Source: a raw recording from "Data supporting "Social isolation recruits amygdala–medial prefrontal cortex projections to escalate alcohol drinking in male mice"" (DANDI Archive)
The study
The authors ask how social isolation and the pathway from the basolateral amygdala to the medial prefrontal cortex affect alcohol drinking and neural responses to alcohol and social contact in male mice.

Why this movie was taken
It is one of many resident-intruder recordings, made before and after 14 days of isolation, with or without stimulation of amygdala axon terminals. Here male C57BL/6J mouse M1-2, not yet isolated, moves freely in its home cage on a no-stimulation day. An unfamiliar juvenile was added roughly 30 s before the clip and stays throughout; contact times are not stored. A one-photon miscroscope on the head images prelimbic cortex through a GRIN lens; GCaMP7f brightens when a neuron is active. The amygdala also received a Chrimson-tdTomato virus, not activated here. Left: background-filtered fluorescence, fixed contrast. Right: each pixel minus its own 25th percentile in the clip, in raw units, not dF/F; black is at or below baseline. The clip is 59.7 s, 200 frames about 0.3 s apart, each averaging 3 raw frames. No scale is recorded. Motion and bleaching were not corrected for this clip, so movement can mimic signal; orientation may be rotated or mirrored. The animals' behaviour is not visible.

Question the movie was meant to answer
What activity do prefrontal neurons show while a juvenile is present before isolation, and where and when does it change?

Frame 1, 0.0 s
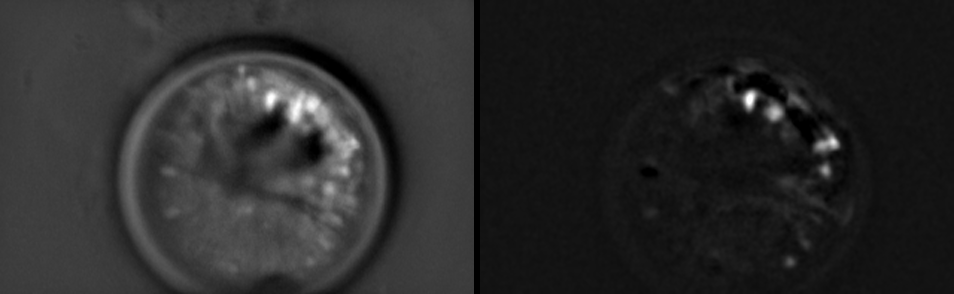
The prelimbic cortex is seen here through a GRIN lens as a network of neurons, normally mostly excitatory pyramidal cells restrained by local interneurons. It receives input from the basolateral amygdala, thalamus and hippocampus, and in other studies subsets of its cells change firing during social approach and contact. When a neuron fires a burst, calcium enters through voltage-gated channels and GCaMP7f brightens within a fraction of a second, then dims as calcium is pumped out, so each flash is a smoothed report of spiking. The amygdala axons carry Chrimson but are not driven, so any activity reflects the animal's own inputs and state, before isolation and with the juvenile already present for about 30 s.

At this moment activity looks sparse. A few compact, soma-sized spots exceed their own baselines: two neighbours beside dark, probably vascular shadows, a close pair and another cell farther along the lens margin, and a dimmer isolated one. Most of the field sits near baseline, although resting fluorescence shows many more labelled cells clustered along that margin. Below-baseline bands hugging the bright spots, and faint streaks along a vessel-like line, suggest the tissue is slightly displaced, so some of these spots may be motion rather than calcium; their time courses should help decide.

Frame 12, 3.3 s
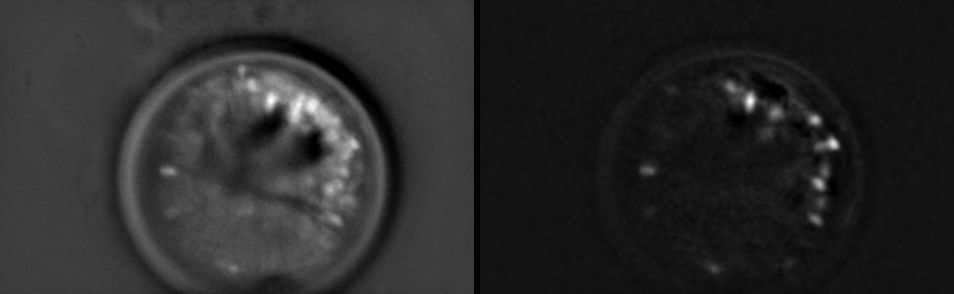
Different prelimbic neurons are now joining the active set one after another, rather than the network firing as a single burst. A cell on the far side of the lens, below its own baseline at the start, brightens by about 1.2 s and stays up. By 1.8 s a cell farther along the crowded margin from the close pair has switched on, while one on the pair's other side brightens more gradually. By 3.3 s another margin cell and one near the opposite edge have appeared. Meanwhile the dimmer of the two vessel-side neighbours and the isolated cell fade, as expected if spiking has slowed or stopped and calcium is being cleared.

Staggered onsets in separated cells, with the vessel-like streaks fading, fit local calcium rises better than a common tissue shift. The brighter vessel-side neighbour slips only slightly from its starting level, so it may be firing still or slowly clearing calcium from a burst before the clip; its shifting dark flanks leave some motion contribution possible. Shifting synaptic drive probably recruits these cells; whether social contact supplies it cannot be told here.

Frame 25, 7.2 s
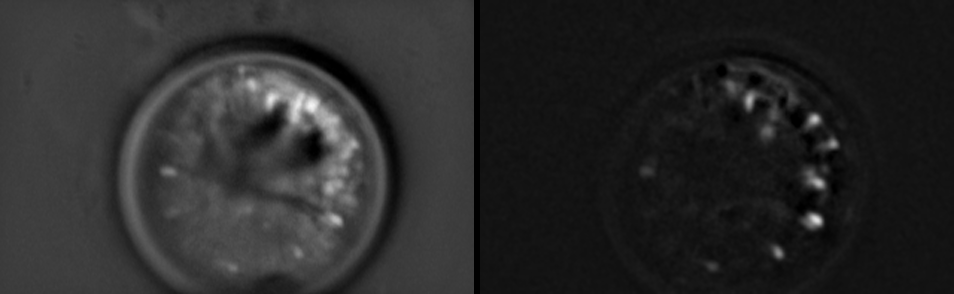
Prelimbic activity is shifting among neurons while the total stays sparse: new cells are recruited as earlier ones decline. The margin cell nearest the end of the thin vessel brightens from 3.3 to about 4.8 s, then stays among the strongest. A previously quiet neuron between it and the opposite edge switches on by 4.5 s and strengthens through about 6 s. Both also brighten in the fluorescence view. Climbs lasting one to two seconds suggest several spikes adding calcium faster than it is cleared; the long bright phase that follows is a slow decline and need not mean continued firing. A blurred spot inward of the crowded margin also rises and persists, probably a deeper, out-of-focus cell, and another appears beside a lit margin cell at 6.6 s.

The far-side cell and the bright vessel-side neighbour fade smoothly over the same seconds, which fits calcium clearing after earlier spikes; neither withdrawal of drive nor inhibition can be seen. By 7.2 s dark patches and curved edges spread along the crowded margin, indicating renewed tissue displacement, so small changes there are unreliable at that moment.

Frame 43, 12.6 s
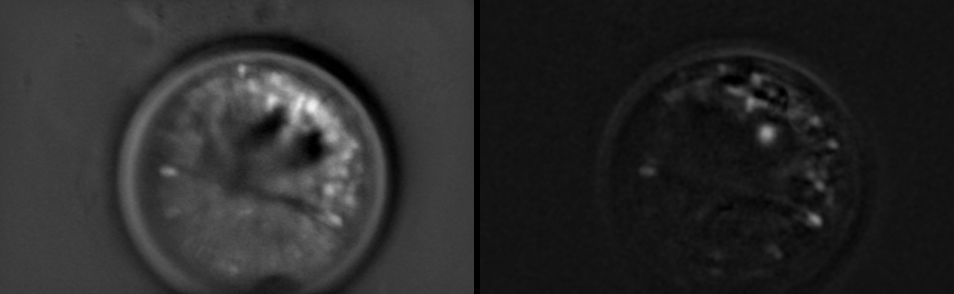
A blurred inward neuron becomes the strongest prelimbic signal while the margin cells lit earlier fade. After dipping slightly until about 9 s, it climbs in steps from 9.6 s to about 12.6 s. A rise this slow probably reflects repeated spikes adding calcium faster than it is removed, not one brief burst. The cell stays round, broad and in place, as expected for calcium rising in a neuron below focus. A second blurred cell, inward of the vascular shadows, rises weakly from about 9.5 s and fades by 12.6 s.

The margin cells, including the one at the vessel's end, and the cell near the opposite edge lose half of their rise over roughly 3–7 s, along similar smooth curves. A decay shared by separate cells more simply reflects slow calcium clearance or slow release from the indicator than tapering firing in each, although weak ongoing spiking is possible. The far-side cell re-brightens sharply by 8.1 s, a second discrete event, so cells keep separate timing. A focus shift could dim some cells while brightening a deeper one, and vessel-like streaks returning at 12.6 s confirm movement then, but the inward cell's rise began earlier.

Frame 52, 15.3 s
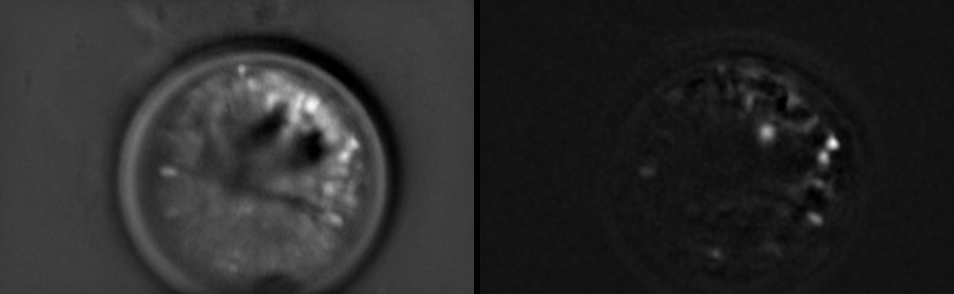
Two neighbouring prelimbic neurons on the crowded margin now become strongly active together, while the deeper inward cell stays high. The one slightly farther from the lens edge emerges first, at 13.2–13.8 s. Its edge-side neighbour is the brighter cell of the close pair lit at the start; it had decayed to a faint remnant, then climbs steeply from 13.8 s and is the brightest cell by 15.3 s. The same neuron is therefore recruited twice within 15 s. Calcium rising for over a second in each suggests repeated spiking. Their closely spaced but unequal onsets could reflect shared excitatory input or local recurrent connections, though scattered light between such close cells may exaggerate their coupling.

The inward cell dims only slightly, as slow clearance alone could allow. The far-side cell fades further, while a weak signal rises beside the earlier opposite-edge cell, in a separate neighbour. The vessel-like streaks are gone by 13.2 s, so the pair's rise starts in fairly stable tissue; displacement artefacts returning along the margin at 15.3 s may distort its final brightness.

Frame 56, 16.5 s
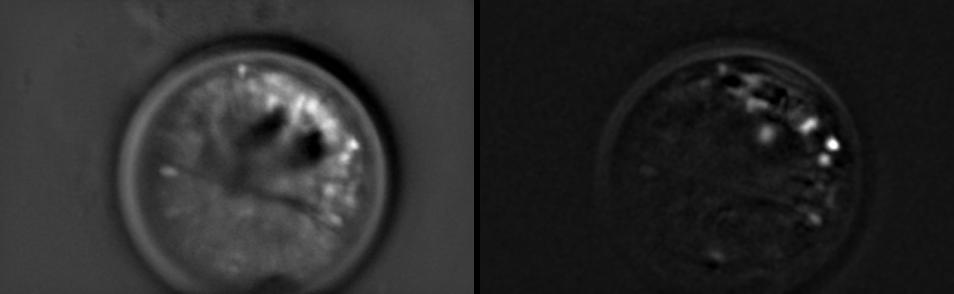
A third prelimbic signal joins the active pair on the crowded margin, so local activity spreads toward the vascular shadows. Only a faint curved streak marks this site at 15.3 s, but a compact, elongated signal strengthens there stepwise through 16.5 s, as expected if repeated spikes keep adding calcium. It lies at or directly beside the margin site lit from about 3 s, so part of this patch is probably being re-engaged. Its length could mean an obliquely oriented soma or two cells that the optics cannot separate. The edge-side member of the pair stays very bright and its partner dims only slightly, so all three overlap. Shared input to neighbouring cells is a plausible cause, but recruitment of one by another cannot be shown.

The deeper inward cell loses part of its rise, as expected while calcium is cleared, although the shift at 16.5 s probably exaggerates its last drop. Rim arcs and vessel-like streaks then reveal fresh displacement, so the margin's sudden patches and the dimming near the vessel's end are unreliable; the third signal's rise began earlier, while displacement was fairly steady.

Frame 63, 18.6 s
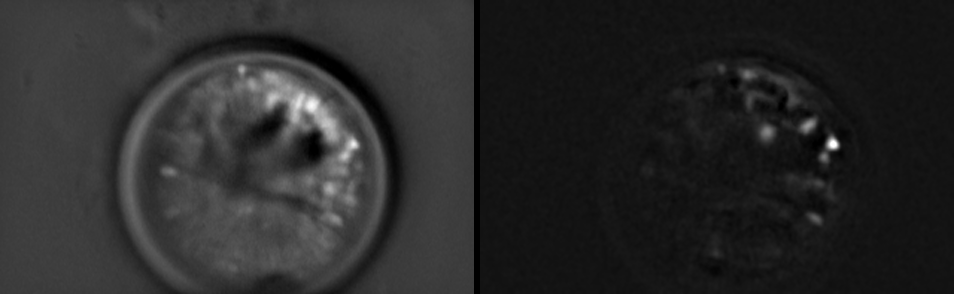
The three margin neurons recruited together now separate in brightness, although this does not by itself show that their firing differs. The edge-side cell peaks near 17 s and has lost only a little of its rise by 18.6 s; it sits at the display limit in the baseline-subtracted view, which hides that slow fall. Its partner has halved since 15.6 s. The elongated third signal peaks around 16.5–16.8 s and then loses about a third. All three fade smoothly, as expected when calcium is cleared after a burst, with differences in spike number, calcium handling or indicator level enough to part them. The third signal stays compact when the rim arcs and margin patches subside at 17.1 s, strengthening the case for calcium there and confirming that the patches were largely displacement.

The deeper inward cell holds steady at about two thirds of its earlier peak, so some spiking may be offsetting clearance. The far-side cell and the weak opposite-edge signal fade, but streaks returning at 18.3–18.6 s make their latest dimming, and slight brightening near the vessel's end, uncertain.

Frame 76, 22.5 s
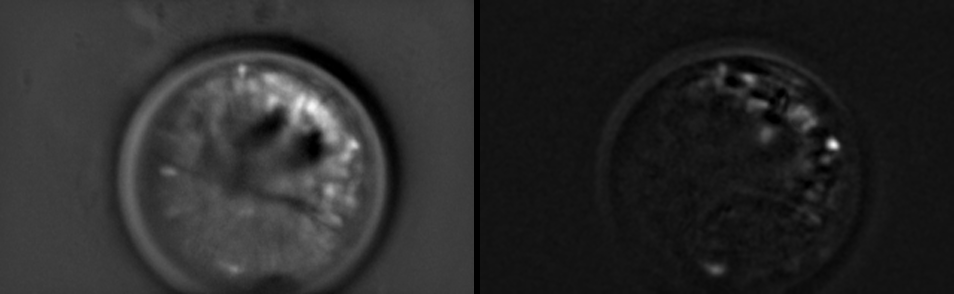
The cell near the opposite edge that was first lit at about 3 s switches on again while other prelimbic cells clear calcium. It is at or below baseline until about 20.4 s, appears by 21.3 s and strengthens through 22.5 s, when it also stands out in the fluorescence view. This is probably a new burst of spiking in the same neuron; the weak signal seen there at about 15 s came from its neighbour. Displacement at 22.5 s may inflate its final brightness, but its onset came earlier.

The inward cell holds until about 20.7 s, then dims without moving, as expected if spiking stops, although a focus shift could contribute. The edge-side cell remains the strongest but is falling slowly; it outlasts its partner and the elongated third signal partly because its rise was larger. A diffuse patch beside that third signal brightens and dims in step with the lens rim, so it is probably mostly displaced tissue. The vessel-end cell's near disappearance is uncertain amid the strong rim arcs at 22.5 s.

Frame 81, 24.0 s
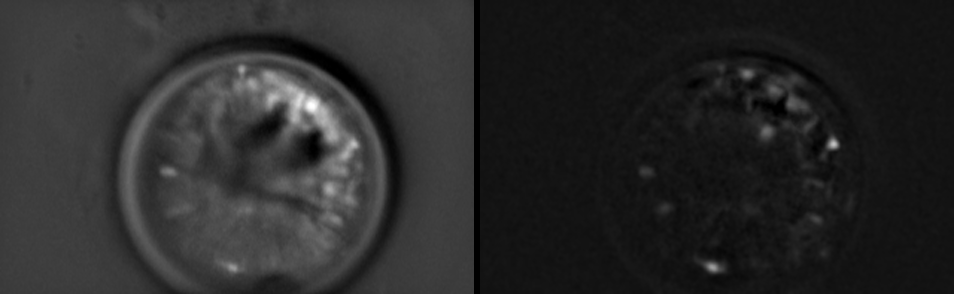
Prelimbic activity now extends to the side of the lens opposite the crowded margin, where two neighbouring neurons switch on almost together. Both are near baseline at 22.5 s, faintly visible at 22.8 s, clear by 23.1 s and still lit at 24.0 s; one is the far-side cell seen earlier. Their onset could reflect shared input. Vessel-like streaks fade as they appear, so recovery from displacement may sharpen it, but both stay compact through the larger shift at 23.7 s, favouring calcium.

The opposite-edge cell strengthens until about 23.7 s, probably through further spiking, which supports a real rise at 22.5 s. The deeper inward cell stops fading and keeps a modest plateau, while the edge-side cell continues its slow decline, now visible because it has dropped below the display limit. Along the crowded margin, patches abruptly change shape or vanish as the rim arcs change, so much of that pattern was displacement, probably including most of the diffuse patch beside the third signal.

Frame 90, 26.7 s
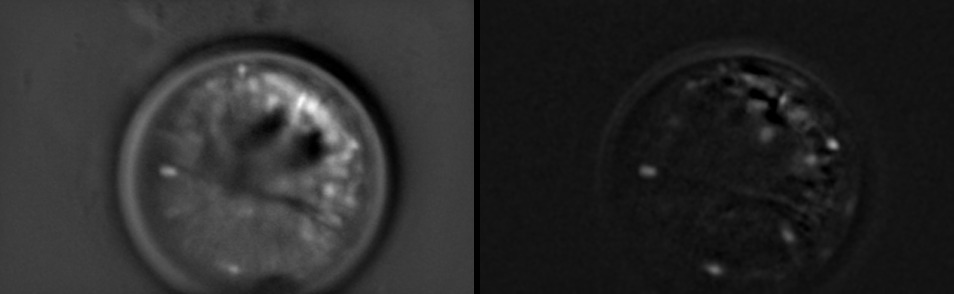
Prelimbic activity keeps changing hands: the two far-side neurons that came on together now separate. Both dim by 24.6–24.9 s; one fades close to baseline by about 25.8 s, while the cell seen earlier brightens again, clearly by 26.4 s, and stands out in the fluorescence view. Any shared drive was therefore brief, and renewed spiking probably re-excites only one of them.

On the inner flank of the edge-side cell, a blurred neuron emerges at 24.9 s and persists. It lies about a cell's width from that cell's earlier partner, which stays near baseline, so this is another neuron. One more, between the vessel's end and the opposite-edge cell, appears at 26.4 s and strengthens by 26.7 s. Vessel-like streaks return at that moment, so this last rise needs later confirmation; the inner-flank cell appeared before that shift.

The opposite-edge cell and the edge-side cell dim smoothly over seconds, as expected while calcium from their earlier bursts is cleared, and the deeper inward cell holds a weak plateau. Patches around the vascular shadows mostly follow displacement.

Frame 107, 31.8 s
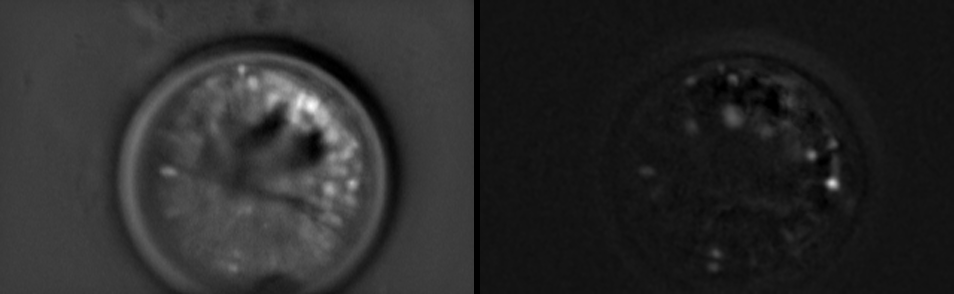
Prelimbic activity returns to the crowded margin with a new set of neurons, while cells active earlier clear their calcium. The inner-flank neuron beside the edge-side cell jumps to a compact, much brighter signal from 27.6 to 28.5 s, a second burst on top of its first, then fades slowly. Farther along the margin, a cell with only a faint streak at its site at 30.0 s is bright by 30.9 s and the strongest by 31.8 s, when it also stands out in the fluorescence view. It keeps strengthening as the rim arcs and vessel-like streaks of 30.9 s subside, favouring calcium.

Inward of the vascular shadows, a broad, blurred neuron, probably below focus, appears by 30.0 s and persists through the same shift as the older inward cell fades. The far-side cell declines steadily. The opposite-edge cell goes on dimming as a close neighbour emerges at about 29.4 s; since the first had been fading for several seconds, this is a separate event, not a handover. The cell between it and the vessel's end outlasts the streaks at 27.6 s, then fades, supporting a brief real transient.

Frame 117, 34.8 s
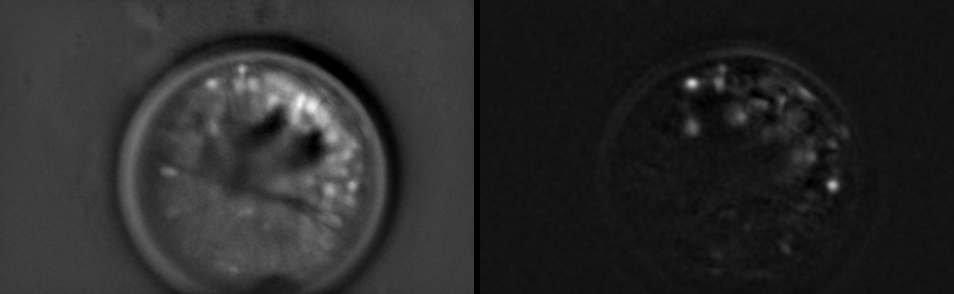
Several prelimbic neurons are recruited within about two seconds, led by one at the end of the crowded margin farthest from the recently recruited cell. Only weakly active until 32.7 s, it brightens by 33.3 s and keeps climbing to become one of the two strongest signals by 34.8 s, also standing out in the fluorescence view. Its rise starts before the rim arcs appear at 33.9 s, favouring calcium from repeated spiking. Just inward, a softer-edged, probably deeper neuron fades, then rebounds from 34.2 s, and a small neighbour along the margin joins it. At the very lens edge beyond the vascular shadows, a narrow signal builds steadily from about 33 s without following the rim's back-and-forth movement, so it is probably a neuron stretched by the lens-edge optics. Shared input could link these cells.

The previously recruited margin cell stays bright through about 33.3 s, then decays. Nearby, a compact cell weakens while a diffuse signal grows beside it from 32.4 s, perhaps a deeper neuron. The broad neuron inward of the shadows stays active, strengthening near 33–34 s. Bar-like patches around the shadows appear with the arcs and are partly displacement. The opposite-edge pair and far-side cells fade towards baseline.

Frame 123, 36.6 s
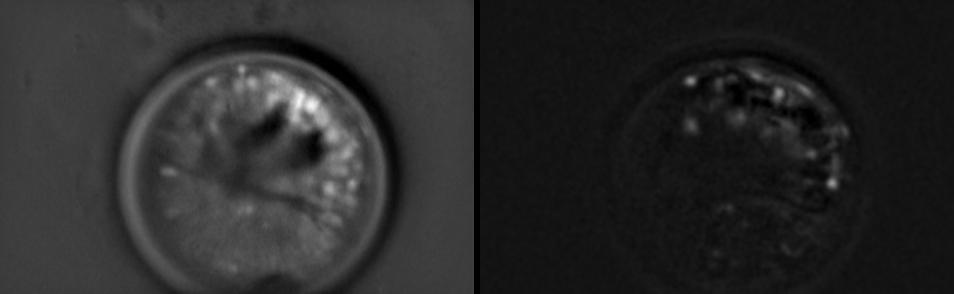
Neurons at the very edge of the lens take over as some of the cells that dominated a moment ago decay. The narrow lens-edge signal beyond the vascular shadows peaks at about 36 s, a second one closer to the margin's end climbs from about 35.4 s to 36.3 s, and a third, near the edge-side cell, rises to a peak at about 36.6 s. They look like streaks along the rim, but the first keeps a smooth time course while the tissue moves back and forth, so at least that one is probably a calcium rise in a neuron stretched by edge optics; displacement contributes more to the other two.

Between the shadows and the lens edge, one of the earlier bar-like patches becomes a compact, elongated signal by 35.7 s and strengthens through 36.6 s, so it probably includes an active neuron. The cell at the margin's end holds its peak until about 35.1 s, then dims over the next second and a half, the strong cell farther along fades more slowly, and the softer-edged and broad neurons dim modestly but stay lit, all consistent with calcium clearing. At 36.6 s a larger shift darkens the neighbouring tissue and outlines the vessel, making the final margin brightness unreliable.

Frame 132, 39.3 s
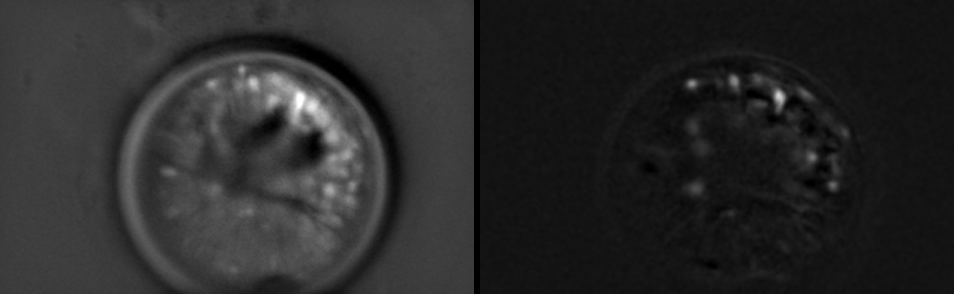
Prelimbic activity builds again along the crowded margin, then reaches neurons deeper in the field. The elongated signal between the vascular shadows and the lens edge strengthens to become the brightest by 39.0 s while the narrow lens-edge signals beside it decay, so a real calcium rise is now more convincing than at 36.6 s. Closer to the margin's end, a cell barely above baseline at 36.6 s climbs from 37.2 s, peaks near 38.4 s, then dims modestly, consistent with a burst of spikes followed by clearance.

Inward of the margin, a blurred, probably out-of-focus neuron appears by 38.4 s and strengthens by 39.0 s, when a fainter one also emerges nearby; shared drive is possible. The long-active margin cell, the softer-edged neuron and the broad one inward of the shadows fade gradually, as calcium from their bursts is cleared. A larger shift at 39.3 s makes the sudden brightening near the long-active margin cell unreliable. The far-side cell is now a below-baseline spot. Its fluorescence has declined smoothly since its last burst, so it has probably just returned to its resting level, which lies below a baseline set partly by its own slow decays.

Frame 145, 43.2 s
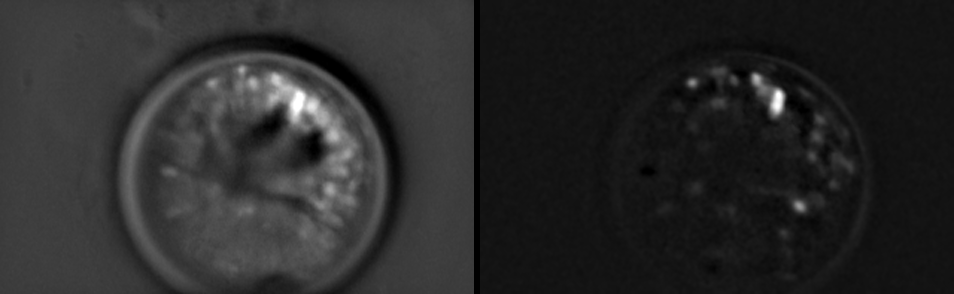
Prelimbic neurons are recruited in quick succession, most strongly beside the vascular shadows. The elongated signal there stays bright and compact as its dark flanks fade by 41.4 s, so its calcium rise is well supported. From 42.0 s it lengthens as its inward end lights up steeply. That end coincides with the dimmer vessel-side neighbour lit at the start, so the signal is probably two adjoining neurons. A neighbour toward the margin's end, faint at 41.4 s, is clear by 42.0 s, and haze filling the gap between them grows with it, perhaps another cell or scattered light.

A neuron near the vessel's end, distinct from the one active early on, appears by 42.0 s and strengthens by 42.6 s, and weaker cells beside the other shadow rise over the same second. Tissue moves little then, and a faint vessel-like streak at 43.2 s comes later, so this grouping favours a shared increase in drive.

Meanwhile the two blurred inward neurons fade by about 42 s and the older broad one weakens, as calcium clears. The far-side spot stays dark and steady while displacement patterns change, as expected for a silent cell at rest.

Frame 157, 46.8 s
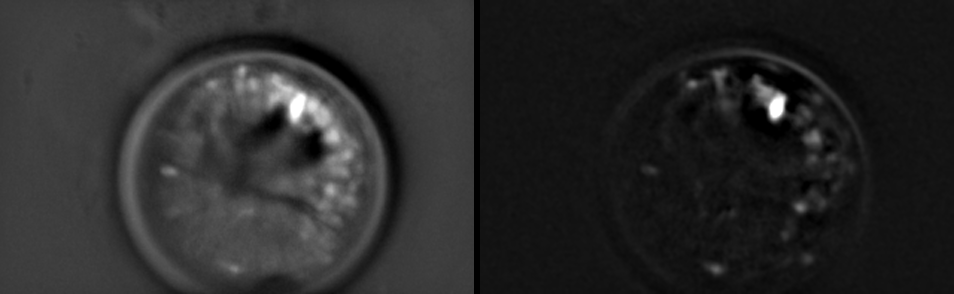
The wave of prelimbic recruitment spreads to widely separated cells while the elongated signal keeps intensifying. Its inward end climbs until it reaches the display limit at about 44.7 s, hiding any later change; a climb lasting almost three seconds suggests repeated spiking. The neighbour dims from 43.8 s as the haze between them grows into a signal of its own, so they no longer rise together. The dark zone around them probably comes from background filtering and movement, and is not evidence of inhibition.

The far-side cell rises from its resting level at 43.2 s to clearly active by 44.4 s, then decays by 46.8 s. A neuron near the opposite edge follows, clear by 45.0 s and still lit. Between the vessel's end and that edge, one cell appears at 43.8 s as another lights beside the vessel-end neuron, and a further one emerges at 44.4–45 s; toward the margin's end a small cell also rises near 44 s. With the onsets just before, about a dozen separated sites switch on within some three seconds, so a common excitatory drive or a change in the animal's state is plausible, though a focus change could contribute. The rim arc at 46.8 s makes new patches by the shadows unreliable.

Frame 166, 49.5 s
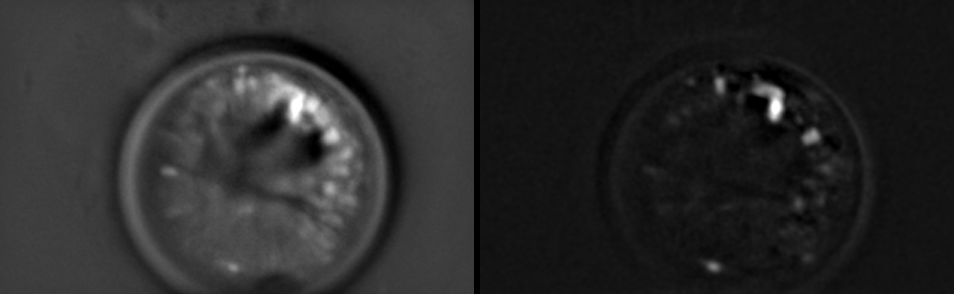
Another neuron on the crowded margin takes up activity, while the two ends of the elongated signal diverge. The new cell, beside the other vascular shadow, is modestly lit at 46.8 s, brightens from about 47.1 s to 48.3 s and stays compact through 49.5 s, probably through renewed spiking. Its rise precedes the fading of the rim arc, which favours calcium over displacement. In the elongated signal the outer end fades from about 48 s, while the inward end stays at the display limit until about 49.2 s, so whether it is still firing or slowly clearing calcium is hidden.

The haze beside it resolves into a curved band as the arc fades. The abrupt change of shape is probably displacement, but the band's brightness has declined only slowly and smoothly since about 46 s, so it probably contains one or more active neurons. Farther toward the margin's end, a diffuse signal condenses into a compact cell as it brightens again by 48.6 s.

The far-side cell decays nearly to baseline by 48.6 s and cells near the vessel's end dim, while the opposite-edge neuron brightens again at about 47.4 s, so their earlier near-joint reactivation is followed by separate firing.

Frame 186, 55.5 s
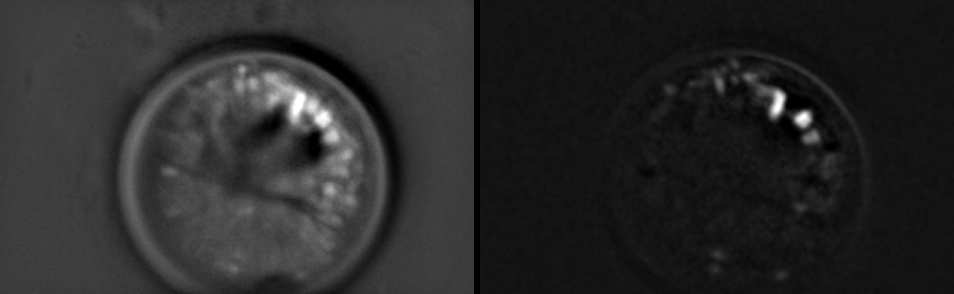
A neuron lying between the elongated signal and the cell beside the other vascular shadow now becomes one of the strongest on the crowded margin. This neuron is only faintly lit through 52.5 s, brightens by 53.4 s and keeps climbing to reach the display limit at about 55.5 s, also standing out in the fluorescence view. Its climb in place, lasting about three seconds, suggests repeated spiking, and it begins before the rim arc strengthens at 55.5 s. The adjacent shadow-side cell holds, then dims slightly, so the neighbours are not locked together.

The elongated signal changes shape because its ends part: the inward end declines slowly from about 51 s, while the outer end, dim at 52 s, brightens again from 53.7 s to 55.2 s. This supports two adjoining neurons and, in the outer one, a new burst of spiking. The curved band beside it persists and fades slowly, as expected for calcium clearing. Toward the margin's end, a small neighbour rises by 52.5 s and weakens by 55.5 s.

The opposite-edge neuron decays by 53.4 s, and weak signals appear nearby by 54–54.6 s. The far-side cell slips below baseline again, continuing its smooth decay toward rest.

